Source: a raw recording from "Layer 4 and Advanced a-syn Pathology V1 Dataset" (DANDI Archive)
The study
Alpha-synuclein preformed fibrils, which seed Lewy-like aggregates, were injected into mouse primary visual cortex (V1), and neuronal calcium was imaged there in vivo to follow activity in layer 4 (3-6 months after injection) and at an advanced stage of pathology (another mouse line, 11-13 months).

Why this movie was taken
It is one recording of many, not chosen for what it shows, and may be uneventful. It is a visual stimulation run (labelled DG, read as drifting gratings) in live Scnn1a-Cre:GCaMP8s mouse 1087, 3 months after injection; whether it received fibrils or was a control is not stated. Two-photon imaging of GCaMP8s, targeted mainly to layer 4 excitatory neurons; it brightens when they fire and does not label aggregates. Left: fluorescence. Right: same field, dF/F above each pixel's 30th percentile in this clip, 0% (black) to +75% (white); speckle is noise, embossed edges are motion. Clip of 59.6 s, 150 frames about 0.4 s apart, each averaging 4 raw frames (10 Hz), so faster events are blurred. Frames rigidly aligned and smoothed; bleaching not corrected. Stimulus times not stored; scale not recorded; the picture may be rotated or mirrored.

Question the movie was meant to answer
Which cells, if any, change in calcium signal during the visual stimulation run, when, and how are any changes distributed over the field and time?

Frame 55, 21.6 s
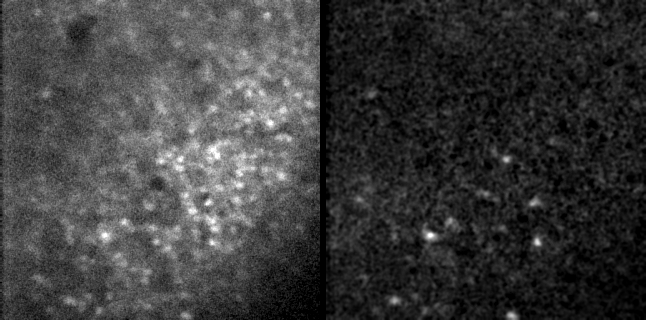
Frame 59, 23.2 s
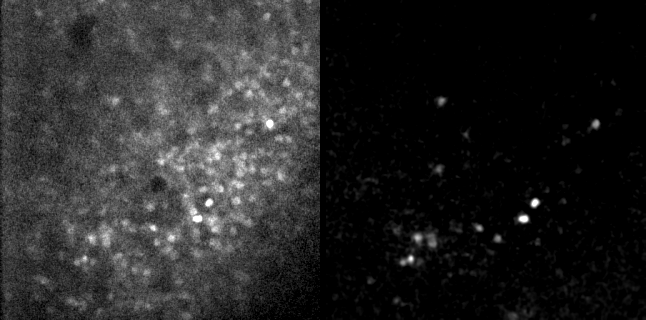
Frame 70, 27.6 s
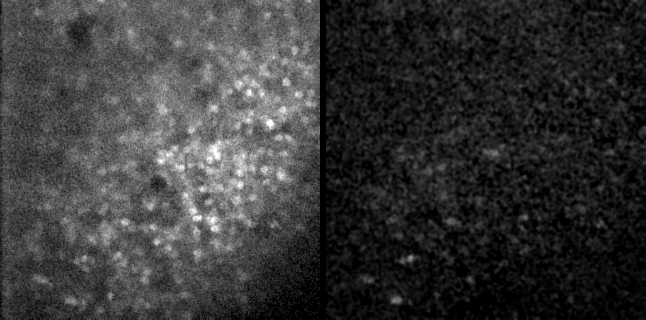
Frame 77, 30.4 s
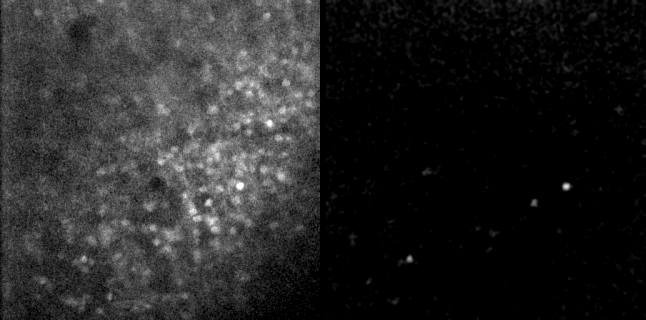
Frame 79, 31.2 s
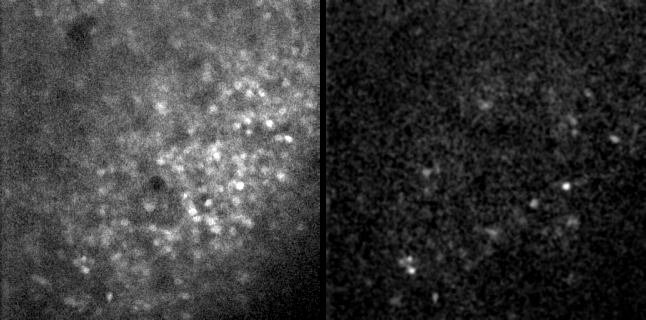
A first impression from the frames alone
Broad neuronal recruitment clusters around brief brain-movement episodes. Frames and notes: the image blurs at 21.6 s, and nine scattered neurons switch on about 0.8 s later at 22.4 s. A sideways jump at 31.2 s coincides with a local burst beyond the vessel and margin onsets. Blur and shifts at 58.4-59.6 s accompany recruitment of about fourteen cells after a long sparse stretch. Known from other work: running and arousal can raise V1 responsiveness and also move the brain. Inference: these may be state-change events (movement or arousal, perhaps startle to a stimulus) rather than orientation-specific grating responses. At 22.4 s the tissue was sharp again and its quiet structure unchanged, which argues against pure focus change there; at 31.2 and 59.2 s plane change is less excluded. Three coincidences chosen after the fact are weak, and the 28.8 s recruitment has no noted movement.

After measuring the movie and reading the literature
Neurons seem to switch on when brain moves
In short recordings from mouse visual cortex more neurons appear to switch on while the brain is visibly jostled, but much of that excess could come from the moving image itself, and a real link between movement and activity is already known.

Mouse V1 neurons become more active when an awake animal moves, and the brain shifts under the microscope at the same moments, so the two are easily confused. The first reader tied three recruitment bursts to three image movements. Rebuilding each frame's displacement shows that the movements are real, up to 1.1 px at 21.2-22.8 s, 0.97 px at 31.2 s and 1.9 px at 58-59.6 s. Two more large episodes, at 7.6-10.8 and 41.6-45.6 s, were missed.

Onsets are 1.6 times as frequent in movement windows (p 0.028), above expectation in 5 of 8 episodes. This falls to 1.39, p 0.067, without the last episode. The decisive tests are unfavourable. In still frames inside the same windows the main-movie ratio is 0.66 (p 0.87), so the excess is confined to moving frames. Falls below baseline, which decaying transients cannot produce, are enriched more than rises (2.08 against 1.34). Clusters at 12.0 and 28.8 s have no movement.

The three cases differ. At 22.4 s strong cells jump 0.3-0.44 in one frame and decay over about 2 s, as calcium does, but 12 cells dim while 11 brighten. At 59.2-59.6 s, 15 brighten and one dims, but the clip ends there. At 31.2 s only two brighten.

The co-occurrence repeats in five of five other movies and survives lateral position regression. Only three of five, all visual runs, keep it in still frames; both spontaneous runs fail. Over 45 episodes in six movies and four mice, 40 have extra rises, but 33 also have extra below-baseline falls. Four-frame averaging and rigid alignment could create some of this.

I favour a mixture: plane shift or deformation, plus some real movement-linked firing (about 50%; about 35% for the main movie alone). Artefact alone is at about 38%. Seen: displacement and brightness changes coincide. Untested: running, arousal or startle as the cause, because behaviour, stimulus times and a structural channel are missing.

No source paper was found. The biology is established: fidgets go with widespread activity in V1, layer 4 included, and are commoner during drifting gratings (PMC9512619); running modulates layer 4 excitatory neurons (PMC5030095); axial movement mimics activity (PMC7318612). Nothing is left as new, and fibril treatment is unknown. The use of this finding is as a warning: check movement before assigning such bursts to gratings or to pathology.

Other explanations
1. Plane shift, deformation or blur alone, about 38%. For: main-movie excess confined to moving frames; 33 of 45 episodes with extra below-baseline falls; up and down together at 8.0 and 22.4 s. Against: calcium-like decay at 22.4 s; 15 up to 1 down at 59.6 s; still-frame excess in 3 of 6 movies.
2. Grating responses that fall near movement, or a startle to the grating, about 9%. For: roughly 4-s rhythm of whole-field brightness in the visual runs (stimulus cycle is inferred); the movies that pass the still-frame test are all visual runs; phase-keeping p 0.133 in the main movie. Against: main-movie onsets and steps have no 4-s rhythm; onset ratios are also raised in both spontaneous runs.
3. Coincidences picked after the fact, about 3% over six movies, more for the main movie alone (p 0.067 without the last episode).
4. Fibril pathology: not testable, treatment is not stated.

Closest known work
Nearest: PMC9512619 (opened in passages): in passively viewing mice, incl. Scnn1a line, layer 4 and V1, startle-like fidgets go with prolonged activity in up to 47% of excitatory neurons; fidgets were commoner during drifting gratings. Same: brief events with scattered recruitment. Differs: behaviour filmed, GCaMP6f, no fibrils. What is left as new here: nothing but the dataset.
PMC5030095 (opened in passages): locomotion responses in layer 4 excitatory V1 neurons like those of layer 2/3. Differs: measured running, no fibrils.
PMC7318612 (opened in passages): axial movement gives false brightness changes in V1 boutons in running mice. Same: the artefact rival. Differs: boutons, z measured.
PMC8643497 (opened in passages): fibril-seeded mice, whisking and stationary epochs separated, registered on a red channel. Differs: striatal seeding, not V1 layer 4.
PMC9518861 (abstract only): two-channel correction of movement artefacts.

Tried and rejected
- Library registration failed on a version mismatch; replaced by cross-correlation.
- First border counter missed 1-px shifts; replaced by a bimodal edge test.
- Frame-wise lag correlation was significant at negative and positive lags because episodes cluster; replaced by episode windows.
- Large-onset test in other6 has 1 onset, so its ratio is meaningless, and the pooled fall value for that setting is undefined; not used.
- Claim that gratings are not needed: weakened, as both spontaneous runs fail the still-frame test.
- Excess falls as mere decay of bursts: rejected as the full account, as falls below baseline are enriched in 5 of 6 movies at p under 0.05.
- Stimulus locking of main-movie onsets: no 4-s rhythm, while other3 onsets show it, so the method can find one.
- Lateral position alone: same cells at displacement-matched frames -0.03 (22.4 s) and +0.07 (59.6 s), against rises 0.24 and 0.20. For 59.6 s the matches are poor, 0.5-2.1 px off.
- Raw-data handling: 4-frame averaging smears movement within a frame and whole-frame rigid alignment leaves deformation, so both could make part of the effect. The clip is a 600-frame excerpt of 1500, and the last episode is cut off by its end. Raw frames were not available to test this.

